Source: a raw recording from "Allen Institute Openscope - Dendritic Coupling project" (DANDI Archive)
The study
Awake, head-fixed mice, free to run on a wheel, watch Gabor-patch sequences or natural movies, habituated first and violated in later sessions. Two depths of a visual cortical area are imaged at once to ask whether coupling between apical dendrites and cell bodies depends on how well input matches prediction.

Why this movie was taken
It covers a blank screen, then regular sequences with no violations. Female mouse 647715, 152 days old, Rbp4-Cre;Camk2a-tTA;Ai93, anteromedial visual area; two-photon GCaMP6f in layer 5 pyramidal neurons (brighter when calcium rises). Left panel: nominal depth 8 µm, aimed at apical dendrites. Right: 348 µm, aimed at cell bodies. A bright cell can ghost at the same spot in the other panel. Blank 0 to 9.8 s; 'rotate' Gabor sequences 9.8 to 50.1 s (four 0.3 s images, then 0.3 s blank, every 1.5 s). Mean running speed 0 to 3 cm/s. Motion-corrected and denoised by the authors; 3 raw frames (9.5 Hz) averaged per frame, about 0.31 s each, so single images are barely resolved. Contrast is fixed but separate per panel, gamma 0.7. Scale not recorded; orientation may be rotated or mirrored.

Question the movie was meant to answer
How does calcium activity in each plane behave during blank screen and regular sequences, and is activity in the two planes related?

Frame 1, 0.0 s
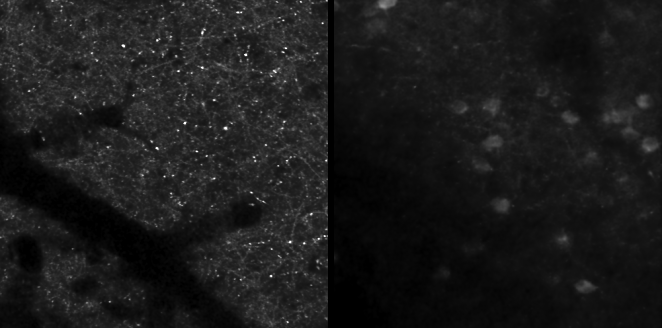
Layer 5 pyramidal neurons are filmed at two ends: their cell bodies deep in the anteromedial visual area, and the superficial layer where their apical tufts branch beneath the pia. From other work, cell bodies integrate mainly feedforward and local input, while tufts receive much long-range feedback that may carry predictions. Back-propagating spikes carry somatic activity up the apical trunk, and dendritic calcium spikes can drive bursts at the soma, so the two compartments may be coupled or act partly independently. GCaMP6f reports the calcium entering during these events. This recording supplies the baseline: a blank screen, then sequences without violations.

With the screen blank, the superficial plane holds a dense mesh of fine processes and bright puncta, probably dendrite segments, spines and some axonal boutons, interrupted by unlabelled blood vessels. In the deep plane some 15 to 20 somata stand out modestly from dim neuropil. A few are rings, because GCaMP is largely excluded from the nucleus. The sparse, darker region below the large surface vessel may partly reflect light lost in blood rather than silent cells. No soma is strikingly bright, but one frame cannot separate resting calcium and expression level from activity, nor show which tuft belongs to which soma.

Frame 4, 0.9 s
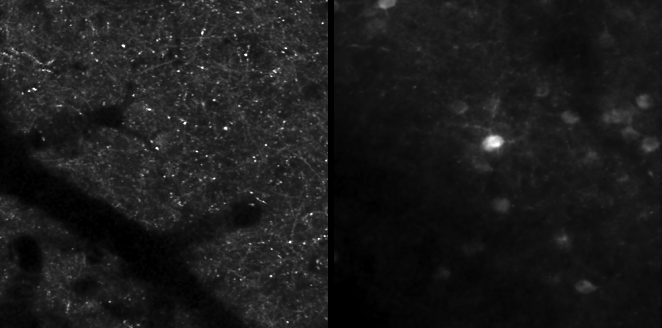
One layer 5 neuron fires while the screen is blank, so no Gabor image is driving it. Its soma brightens by 0.6 s and far more by 0.9 s, while most neighbours stay at rest. GCaMP6f responds to a single spike within about a tenth of a second, so this continuing climb probably reflects a train or burst of spikes. Thin processes next to the soma light up with it, probably basal or oblique dendrites where back-propagating spikes open calcium channels.

In the tuft layer, a winding dendrite far to one side, with some nearby puncta, also brightens by 0.6 s and stays bright. It is not the soma's ghost, which may be the faint haze at the matching spot. It could be a tuft branch of the firing cell, reached by back-propagating spikes or a dendritic calcium spike, or belong to a neuron whose soma is out of view. One coincidence, sampled at 0.3 s, establishes neither identity nor which compartment led.

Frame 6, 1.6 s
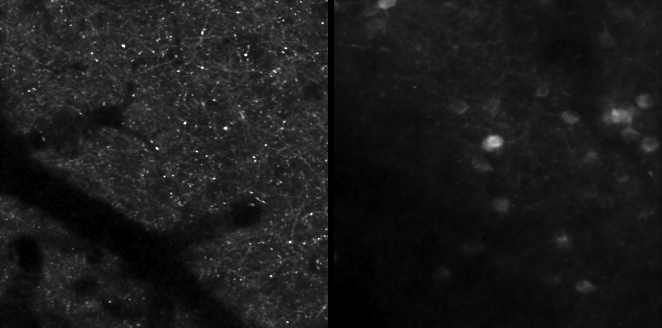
The first neuron has probably stopped firing, or slowed, and is clearing its calcium, while a second site becomes active, still with a blank screen. The first soma dims only partly by 1.6 s, but its thin processes are already dim at 1.3 s and almost lost by 1.6 s. Thin dendrites have more membrane per volume, so pumps and exchangers can empty them faster; the slow somatic decline also includes calcium leaving GCaMP6f, so it does not trace spiking directly.

The winding tuft dendrite follows a similar course, weaker at 1.3 s and back in the mesh by 1.6 s. Its matching rise and fall makes a link with the first cell more plausible, but this is still one event.

Between 1.3 and 1.6 s, a cluster of overlapping somata off to one side brightens abruptly, probably one neuron starting to spike, perhaps two. No long dendrite lights up with it in the tuft layer; only one short stretch of process and a few puncta brighten in the same frame. If these belong to the cluster, most of its tuft lies outside that thin plane, or its spikes did not invade it strongly.

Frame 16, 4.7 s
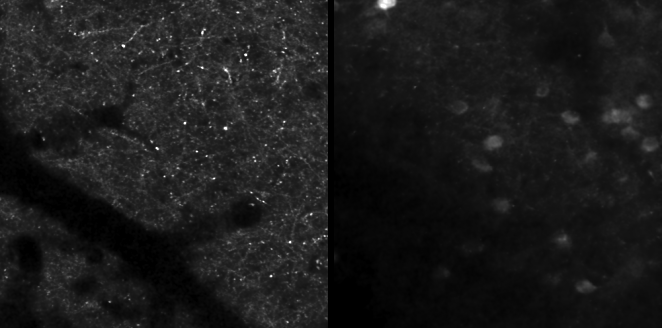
Activity passes between cells and compartments while the screen stays blank, and the tuft layer becomes much more active by 4.7 s. The first soma and the clustered somata clear most of their calcium by about 3 s. At 2.5 s a tuft dendrite brightens along its length with no comparable somatic rise, then fades by 3.2 s. Its soma may lie outside the deep plane, or the event may have been confined to the dendrite.

By 3.8 s a soma at the field's edge fires strongly enough to saturate, probably a burst, and has dimmed by 4.7 s. The patch at its matching superficial spot is probably its ghost, but a short tuft segment elsewhere rises and falls with it and could be its branch.

At 4.7 s several separated tuft dendrites light together, while the soma cluster rises only modestly. They may be branches of one neuron invaded by back-propagating or dendritic spikes, or tufts of several neurons receiving shared input.

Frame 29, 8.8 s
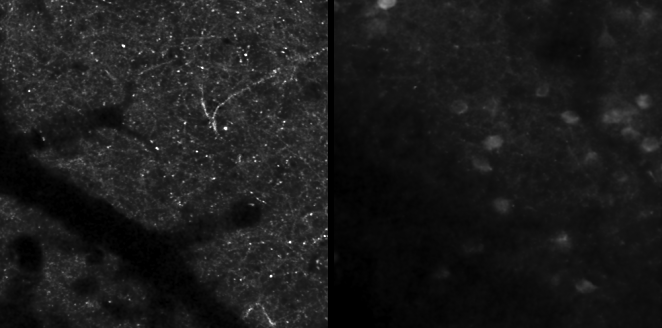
Layer 5 activity keeps moving through different neurons under the blank screen, and by 8.8 s it is strong in the tuft layer with no matching somatic response. The dendrites of 4.7 s and the soma cluster both peak at 5.0 s; the dendrites are dark by 5.7 s, while the cluster is still falling at 6.0 s. The puncta and short process that lit with the cluster at 1.6 s light again, so some of these branches probably belong to it, and this stronger burst may have invaded more of its tuft. Rising together at this spacing cannot show which end led. Other somata brighten weakly and briefly between 5.4 and 7.2 s.

At 7.2 s several tuft segments and a soma at the corner of the field brighten in the same frame and peak together at 7.6 s. The segments are gone by 8.2 s, but the soma is still partly filled. Fast clearance from thin branches could explain this if they are one cell, although two dimmer somata were also active then.

At 8.8 s a forked dendrite and a separate curved branch fill with calcium along their lengths. This suggests regenerative dendritic spikes or back-propagating spikes rather than input to single spines. Their somatic partner may be out of view, so an isolated tuft event is not established.

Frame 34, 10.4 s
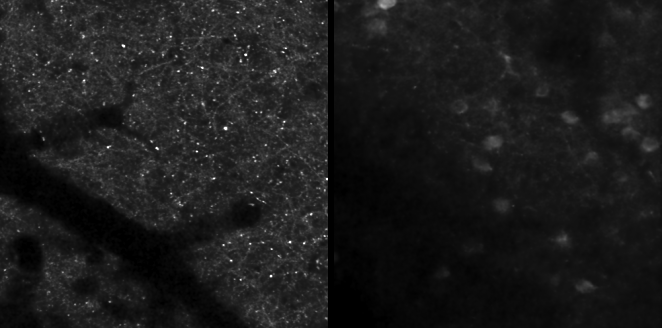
The two tuft dendrites clear their calcium within a few hundred milliseconds. The curved branch is almost gone by 9.1 s, and the fork is much dimmer then and only a faint trace by 9.5 s. This favours one brief event over a sustained plateau. No deep soma brightens clearly during it, and the edge soma is dimming, so their somatic partner remains unidentified.

The Gabor sequence starts at 9.8 s without recruiting most cells. The mesh in both planes does brighten diffusely by a few percent over the next second, perhaps weak shared input to the neuropil, though stray light or slow drift could add to it. One soma just above the central neuron rises at 9.8 to 10.1 s, with a row of puncta in the tuft layer, but it had also been active under the blank screen.

A slender, branched process in the deep plane fills with calcium at 10.1 s and further by 10.4 s. It is probably a dendritic branch point of a neuron whose soma lies just outside this plane, and it has no clear counterpart in the tuft layer. It had not filled under the blank screen, so a response to the first images is possible, but only repetition with later sequences could link it to the stimulus.

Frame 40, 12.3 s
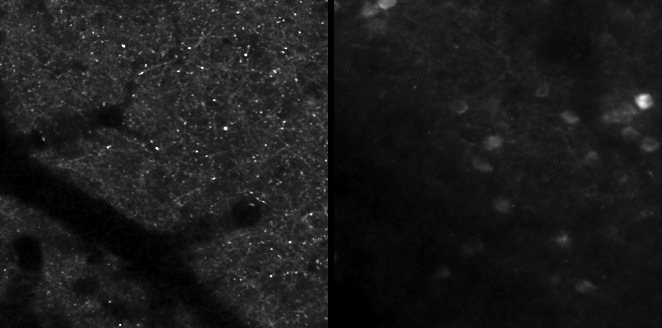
A layer 5 neuron beside the soma cluster fires strongly in the second Gabor sequence. Its soma rises by 12.0 s and jumps at 12.3 s, probably a growing spike train, while most neighbours stay near rest. It showed no comparable rise at the matching time in the first sequence, so stimulus drive remains possible but unproven. No clear tuft dendrite joins it; its branches may lie outside the superficial plane. A soma at the field's far edge also brightens briefly at 12.3 s.

Around 11.0 s the fork that filled at 8.8 s and its companion at the lower field edge fill again, more weakly, then mostly fade by 11.7 s. Branches that light together twice probably belong to one neuron. The edge soma and part of the soma cluster rise modestly at 11.0 s, but neither did so at 8.8 s, which argues against either as the source. A separate bright segment at another field edge also lights at 11.0 to 11.3 s.

The deep branched process empties gradually, nearly gone by 12.0 s, slower than the thin tuft branches, perhaps because it is thicker. It does not refill at the matching time in the second sequence, which weakens a reliable stimulus response.

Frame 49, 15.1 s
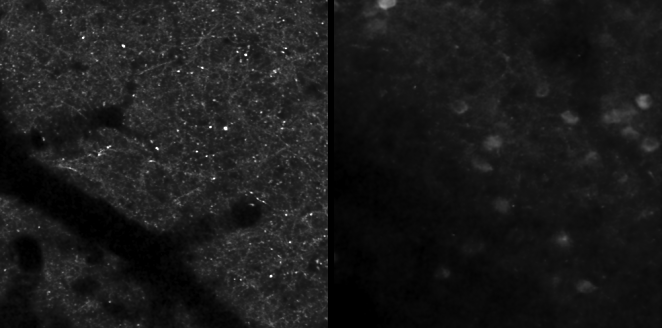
The neuron beside the soma cluster fires a second time. Its calcium falls to about half by 12.9 s, climbs again from 13.2 s and passes its earlier peak at 13.6 s, so a new spike train has probably added to calcium not yet cleared. It then dims steadily to 15.1 s. The first rise began about 0.7 s into its sequence and this one about 0.4 s into the next, while the first sequence evoked none and the fourth shows none so far, so stimulus locking remains unproven.

In the tuft layer, a short oblique segment brightens at 13.6 s and fades with this burst, away from the soma's ghost, and could be its branch. A second branch at the upper field edge fills from 13.2 s and is gone by 14.2 s.

The deep branched process refills at 13.9 to 14.2 s and is almost empty by 15.1 s. It rose earlier within the first sequence, weakening a fixed image response. It peaks after this burst, and each has also been active without the other, arguing against one cell.

A short segment beside the large vessel brightens near 14.2 s and fades; other branches along that vessel begin to light at 15.1 s while no soma rises. Their source may be out of view, so uncoupled tuft activity is not established.

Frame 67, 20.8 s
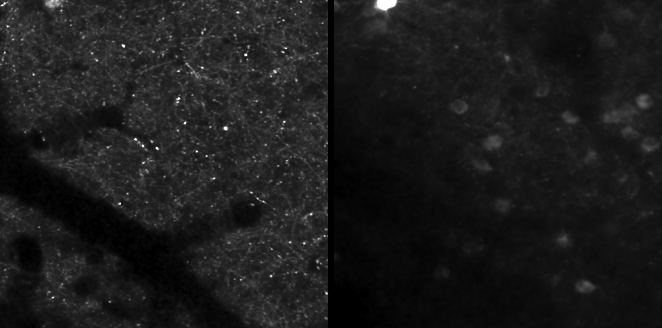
A layer 5 neuron at the field's edge fires repeatedly during the regular sequences. Its soma saturates from 18.0 to 18.9 s, falls by 19.9 s and saturates again by 20.5 s, so new spikes, probably a fresh burst, have refilled it. The superficial patch at the matching spot is its likely ghost. A ring-shaped soma toward the middle of the field fires once with its first burst, rising at 18.0 s and peaking at 18.3 s. Near the opposite corner, another soma rises at 19.5 s, peaks at 19.9 s and is mostly cleared by 20.8 s. A tuft segment at the nearby field edge brightens with it, but also lit at 18.3 s when that soma was at rest, so it is a doubtful branch.

At 17.0 s the deep branched process refills together with a soma nearby. It refills again at 20.5 to 20.8 s without that soma, which makes it an unlikely source.

The tuft branch beside the large vessel, lit at 15.4 s, lights again at 18.9 s. At 20.5 to 20.8 s several other tuft segments and puncta brighten as the edge soma refills. Neither set follows every somatic rise, arguing against fixed coupling to that cell, though brief tuft transients could fall between views. Most somata stay near rest, so the sequences produce no shared response.

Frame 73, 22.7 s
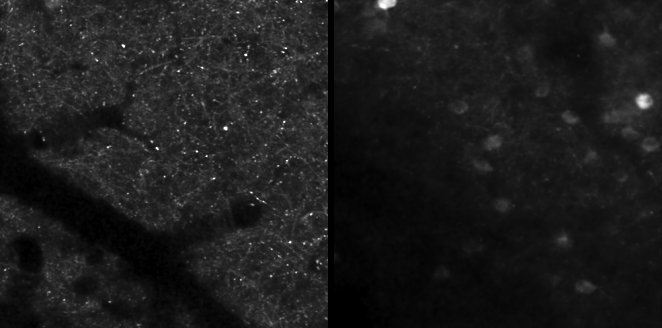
A layer 5 neuron beside the soma cluster, the one that fired at 12.3 and 13.6 s, spikes strongly again. Its soma stays at rest through 22.4 s, then lights abruptly at 22.7 s, as expected for a brief burst. This is about 0.9 s into a sequence, like its first burst, so drive by a late image is possible. It did not respond at the matching time in the preceding sequence. The short oblique tuft segment that lit with its burst at 13.6 s brightens again at 22.7 s, more weakly. A second coincidence makes a branch of this cell more plausible.

An upper pyramidal soma rises at 21.1 s, peaks around 21.4 s and fades, then rises again at 22.7 s to roughly two thirds of its first increase. It therefore probably spikes twice, the second time together with the neuron beside the cluster.

The tuft segments lit at 20.8 s are mostly dark by 21.1 s, while the edge soma stays saturated until about 21.7 s and then dims. If they do belong together, the thin branches clear calcium far sooner than the cell body; this one pairing cannot establish that.

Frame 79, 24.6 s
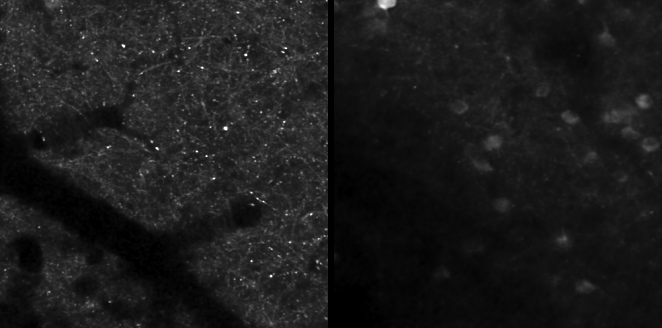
The layer 5 neuron beside the soma cluster has probably stopped spiking and is clearing its calcium. Its soma climbs further to a peak at 23.0 s, then falls steadily to near rest by 24.6 s, with no second rise like the one at 13.6 s. It stays silent late in the next sequence, around 24.3 s. A related study with this Gabor design redrew patch orientations in every repeat and changed their mean between sequences (PMC10860604), so if that holds here, a skipped sequence need not mean an unreliable response. Internal state or local network input could equally set when it fires.

A small soma nearer the centre, barely visible before, brightens at 23.6 to 24.0 s and fades by 24.3 s, consistent with one or a few spikes.

In the tuft layer, a thin branch along the large vessel fills at 23.3 s and has largely cleared by 24.0 s. Back-propagating spikes reach tufts within milliseconds, so brightening after the large soma peaked makes that burst an unlikely source. A soma out of view, or local dendritic input, remains possible.

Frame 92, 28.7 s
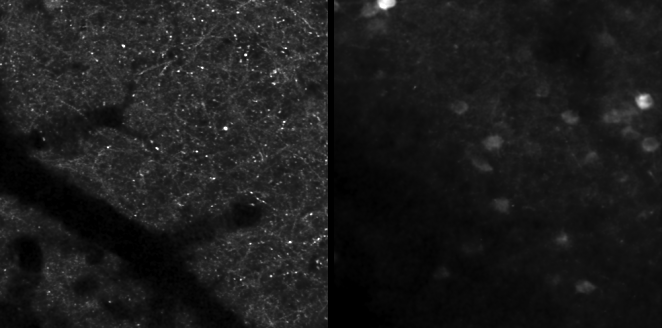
The layer 5 neuron beside the soma cluster fires again: its soma rests through 28.4 s and is bright by 28.7 s, probably after a brief burst. This is its third burst to begin 0.7 to 0.9 s into a sequence, but the one at 13.2 s began earlier and the two preceding sequences evoked none, so drive by a late image stays uncertain. The short oblique tuft segment seen with its earlier bursts lights again at 28.7 s, strengthening that pairing. Branches at the upper field edge were already lit at 28.4 s, before the soma rose, and probably have another source.

The edge soma saturates from 24.9 s, dims by 26.8 s, refills at 27.1 s and falls by 28.7 s, suggesting renewed bursts. At 25.2 s a fork, a long branch and a bent segment at the lower field edge fill together and nearly clear by 25.8 s. This is the set that lit at 8.8 and 11.0 s, and at 8.8 s the edge soma was dimming, so the set is probably one neuron's tuft but not that cell's. Different short segments near the vessels light at 25.5 and 27.4 s, each soon gone. The cluster also rises briefly at 26.8 s.

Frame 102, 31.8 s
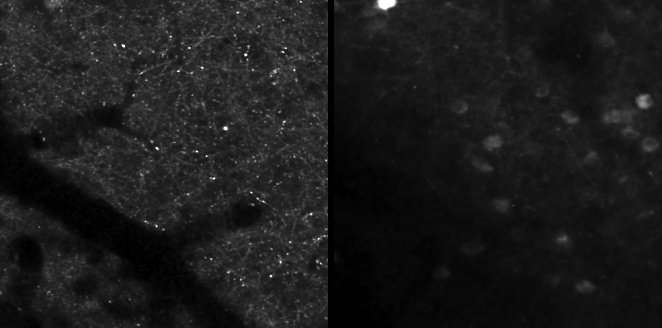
The layer 5 neuron beside the soma cluster bursts repeatedly. Its soma peaks at 29.0 s, dips at 29.3 s, refills at 29.6 s and climbs again to near saturation at 30.3 s before emptying steadily to 31.8 s. The middle rise begins just after a sequence starts, and the cell keeps dimming about 1 s into the next sequence, so these bursts do not keep to a late image.

The short oblique tuft segment peaks with the soma at 29.0 s and lights again, more weakly, at 30.3 s, so it repeatedly follows this cell and is probably its branch. At 29.0 s many other tuft segments also fill together, and most are dark by 29.6 s; they did not join the cell's earlier bursts, so other neurons probably supplied them. At 30.3 s one arm of the fork and the curved lower-edge branch fill again. That set also lit at 8.8, 11.0 and 25.2 s with this soma at rest, so it is unlikely to belong to it. Two small somata also rise around then.

The edge soma dims to 30.9 s and refills abruptly by 31.2 s, early in a sequence, without a clear new dendrite. A row of puncta along the large vessel had begun to light at 30.9 s, so that burst probably did not start them.

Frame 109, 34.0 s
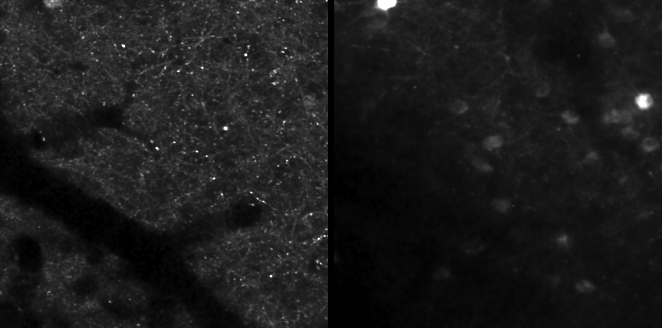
The layer 5 neuron beside the soma cluster fires again, this time at the start of a sequence. Its soma keeps only a modest calcium level through 33.4 s, begins to rise at 33.7 s and jumps to saturation at 34.0 s, probably a strong burst. The new sequence began near 33.8 s, and the cell had shown no rise late in the preceding one. This weakens the case for a late-image response: an early image could have driven this burst, but so could internal state or local network input. Its short oblique tuft segment brightens at 34.0 s, again with the soma, so that pairing holds while the segments seen at 30.3 s stay dark.

The edge soma clears calcium until 33.1 s, rises slightly at 33.4 s and refills abruptly at 33.7 s. Both cells therefore rise within about one frame, and a shared input is possible, though they usually fire apart. A short tuft segment at the lower field edge is already bright at 33.4 s, peaks at 33.7 s and is gone by 34.0 s. It also lit at 18.3 s during an edge-cell burst, but again at 19.9 s as that soma dimmed, so its source is open. The deep branched process also rises modestly around 33.4 s.

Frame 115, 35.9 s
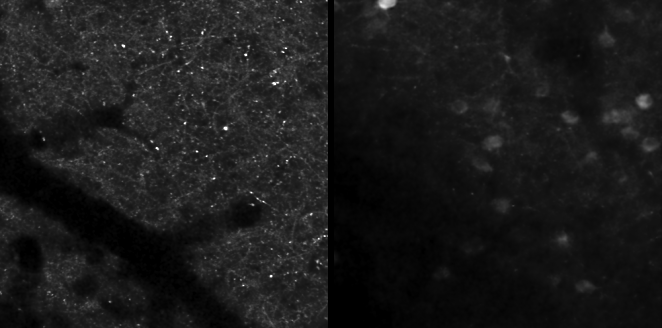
The two strongly active layer 5 neurons have probably stopped bursting and are clearing their calcium. The soma beside the cluster is still very bright at 34.4 s, falls quickly by 35.0 s and then more slowly, staying above rest at 35.9 s. It does not rise again about 1 s into this sequence, near 34.8 s, so its burst near sequence onset replaced rather than preceded a late one. The edge soma dims over the same period. Shared decline need not mean shared drive, since both simply unload calcium. The adjoining soma cluster rises briefly at 34.4 s.

The deep branched process fills again, from 35.0 s to a peak near 35.9 s. An upper pyramidal soma also brightens at 34.4 s and again at 35.6 s, with its process. Other somata keep their brightness, so both are probably real activity rather than a focal shift.

In the tuft layer, only two small groups of puncta brighten around 35.3 to 35.9 s, and one of them had also lit near 33.1 s. They may be spines, boutons or short branch segments. Both bright somata are dimming then, so neither is a likely source.

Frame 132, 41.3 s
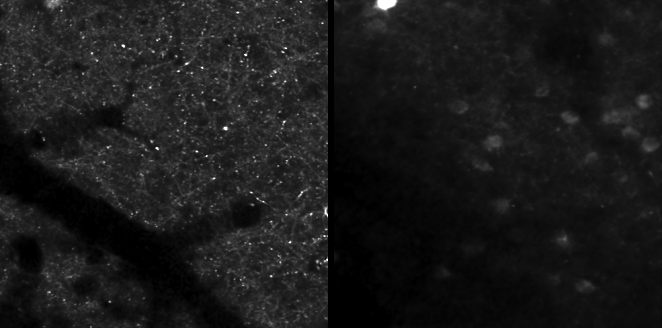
The edge layer 5 neuron refills with calcium twice, probably by new bursts, while several tuft branch sets seen earlier light again. Its soma rises from 36.2 s and is saturated at 36.6 s, as the fork, long branch and bent lower-edge segment fill together; they are dark by 37.8 s. This set has now filled at 8.8, 11.0, 25.2, 30.3 and 36.6 s, yet the edge soma was dimming at 8.8 s and flat at 30.3 s, so the fork probably belongs to a neuron out of view. At 41.0 s the edge soma saturates again without the fork; the bright segments near the field's edge then are those of 11.3 s.

Other sets also return without their earlier somatic partners. The segments that lit with the corner soma at 7.6 s fill at 37.2 s while that soma rests, and part of the set that lit with the soma cluster at 5.0 s fills at 37.8 s without it. One coincidence was therefore a poor guide to identity. A branched dendrite near the large vessel lights at 39.4 to 39.7 s with no clear somatic rise.

The neuron beside the soma cluster drifts down to rest with no burst. Both edge-cell refillings begin just before a sequence starts, so its onset did not trigger them.

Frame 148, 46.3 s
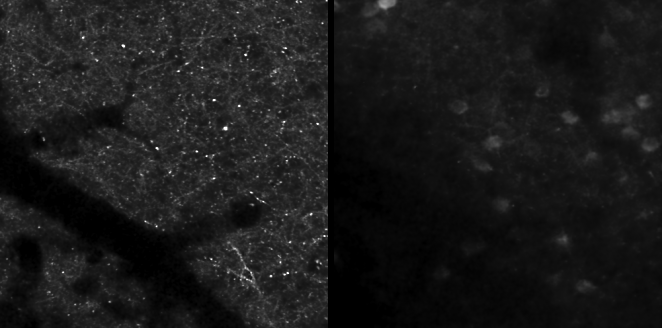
The tuft layer produces one of its largest joint events so far, at 41.9 s, without a matching somatic burst. A small fork, branches lining the large vessel and several segments across it begin to fill at 41.6 s, peak together at 41.9 s and are mostly dark by 42.6 s. The edge soma is dimming from its burst at 41.0 s and no other soma rises clearly, so the event probably reflects the tuft of a neuron out of view, or several tufts sharing input. The deep branched process fills only afterwards, at 42.2 to 42.6 s.

The edge soma loses its saturation, rises slightly at 42.6 s and dims through 44.8 s. At 45.4 s an adjoining soma lights next to it and has largely cleared by 46.3 s. Two active cells this close mean some earlier signal at that edge could have been shared.

Different tuft branches light at 43.5 to 43.8 s and at 44.8 s. At 46.3 s a branched dendrite fills along its length, probably through back-propagating or dendritic spikes. It is the one that lit at 39.7 s, again with no somatic rise, so its soma is probably out of view. Most somata rest throughout, so the sequences again evoke no shared response.

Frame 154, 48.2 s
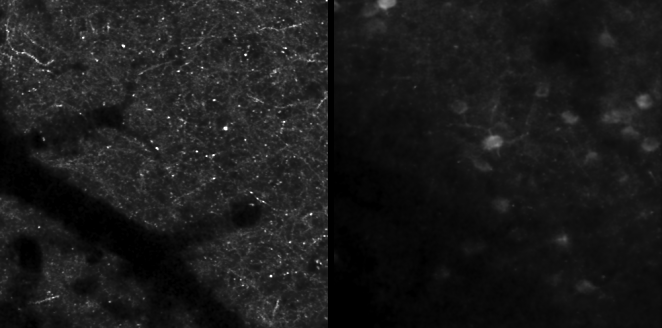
A layer 5 neuron near the centre of the deep plane fires at 48.2 s, and several widely spaced tuft branches fill with calcium at the same moment. Its soma stays flat through 47.9 s, then rises as thin processes radiating from it light up, probably basal or oblique dendrites invaded by back-propagating spikes. A winding tuft dendrite far to one side brightens with it. This is the soma and winding dendrite paired at 0.9 s, and neither has fired clearly in between, so the second coincidence strengthens their link. Branches on the opposite side of the field also fill, but the same ones lit at 43.8 s while this soma rested, so they probably belong to another neuron.

Earlier, the repeatedly active soma beside the cluster brightens from 46.6 s and peaks at 47.0 s, late in a sequence; its bursts have begun at many different times within sequences, so this adds little to a late-image response. Its short oblique tuft segment brightens only faintly. An upper pyramidal soma rises briefly at 47.0 to 47.3 s. The branched tuft dendrite of 46.3 s is emptying as the first of these somata rises, so that soma's main burst is an unlikely cause.

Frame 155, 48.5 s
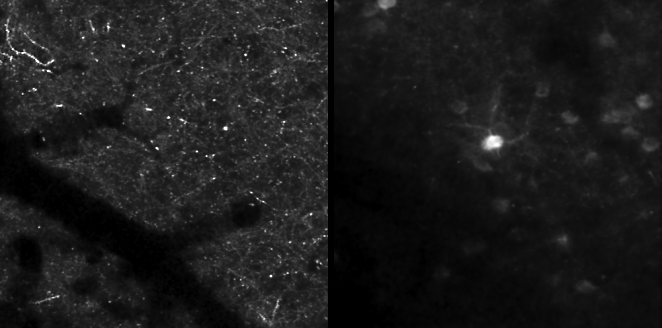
The central layer 5 neuron keeps spiking, probably in a train or burst, as its soma climbs from moderately bright to saturated within one frame. The processes radiating from it brighten less. Neighbouring somata stay near rest, so this is one cell's event rather than a local population response.

In the tuft layer, the winding dendrite fills further and now shows as a continuous loop of branches, while short segments near it and beside the adjacent vessel also brighten. This joint rise strengthens the pairing suggested at 0.9 and 48.2 s, and it fits back-propagating spikes or a dendritic calcium spike in one neuron. Both compartments were already active at 48.2 s, so which led is unresolved. Branches on the opposite side of the field instead fade as the soma climbs, making them less likely parts of this tuft.

The similar event under the blank screen shows that, if this is the same cell, it needs no Gabor image to fire.

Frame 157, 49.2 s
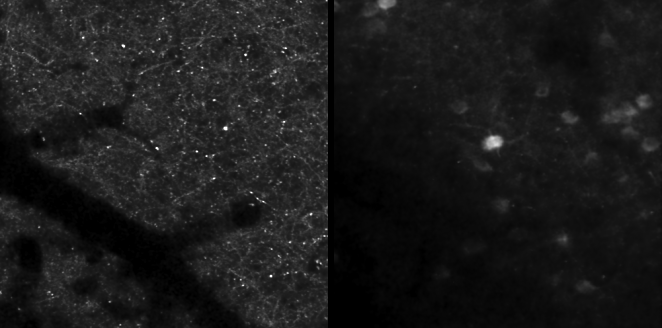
The central layer 5 neuron has probably stopped its burst and is clearing calcium, fastest from its thin branches. The soma is still near its peak at 48.8 s and keeps about 60% of its rise at 49.2 s, when the processes radiating from it keep about a third.

The winding tuft dendrite empties faster still: it is clearly dimmer at 48.8 s and keeps only about a tenth of its rise at 49.2 s. Nearby segments and the small fork at the lower field edge fade too, but shared clearance cannot show that they belong to one tuft. This repeats the order seen after 0.9 s, with tuft and thin processes clearing before the soma, so it supports the proposed pairing and argues against a prolonged tuft plateau outlasting the spikes.

A new Gabor sequence begins near 48.8 s without refilling this cell. One part of the soma cluster rises by more than half at 49.2 s, probably a few spikes in one of its cells, and most other neurons stay near rest.

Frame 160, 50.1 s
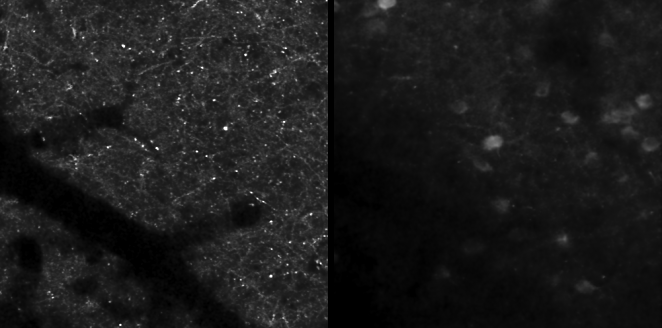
The central layer 5 neuron clears its calcium without firing again, while activity in the tuft layer moves to other branches. Its soma dims steadily from 49.2 to 50.1 s but stays above rest, and the winding tuft dendrite does not refill, consistent with one finished event in both compartments.

Short tuft segments at the far edge fill at 49.5 s and weaken by 49.8 s. They are the ones that lit at 43.8 and 48.2 s, and only the middle event coincided with the central soma, so they are probably not its branches. At 50.1 s, in the blank between two sequences, many separate segments at other edges and beside the vessel brighten together. No soma clearly rises with them, so unseen neurons probably supply some of these tufts.

Overall, activity is sparse under both blank screen and sequences, without a reliable shared spiking response. The two planes are sometimes related, best supported by this neuron's repeated pairing and by the short oblique segment that lit with most bursts of the neuron beside the cluster. Unmatched tuft events cannot prove independence: in primary visual cortex nearly all tuft events accompanied somatic ones while about 40% of somatic events faded before the tuft (PMC6974354), so unmatched tufts here probably have somata out of view.

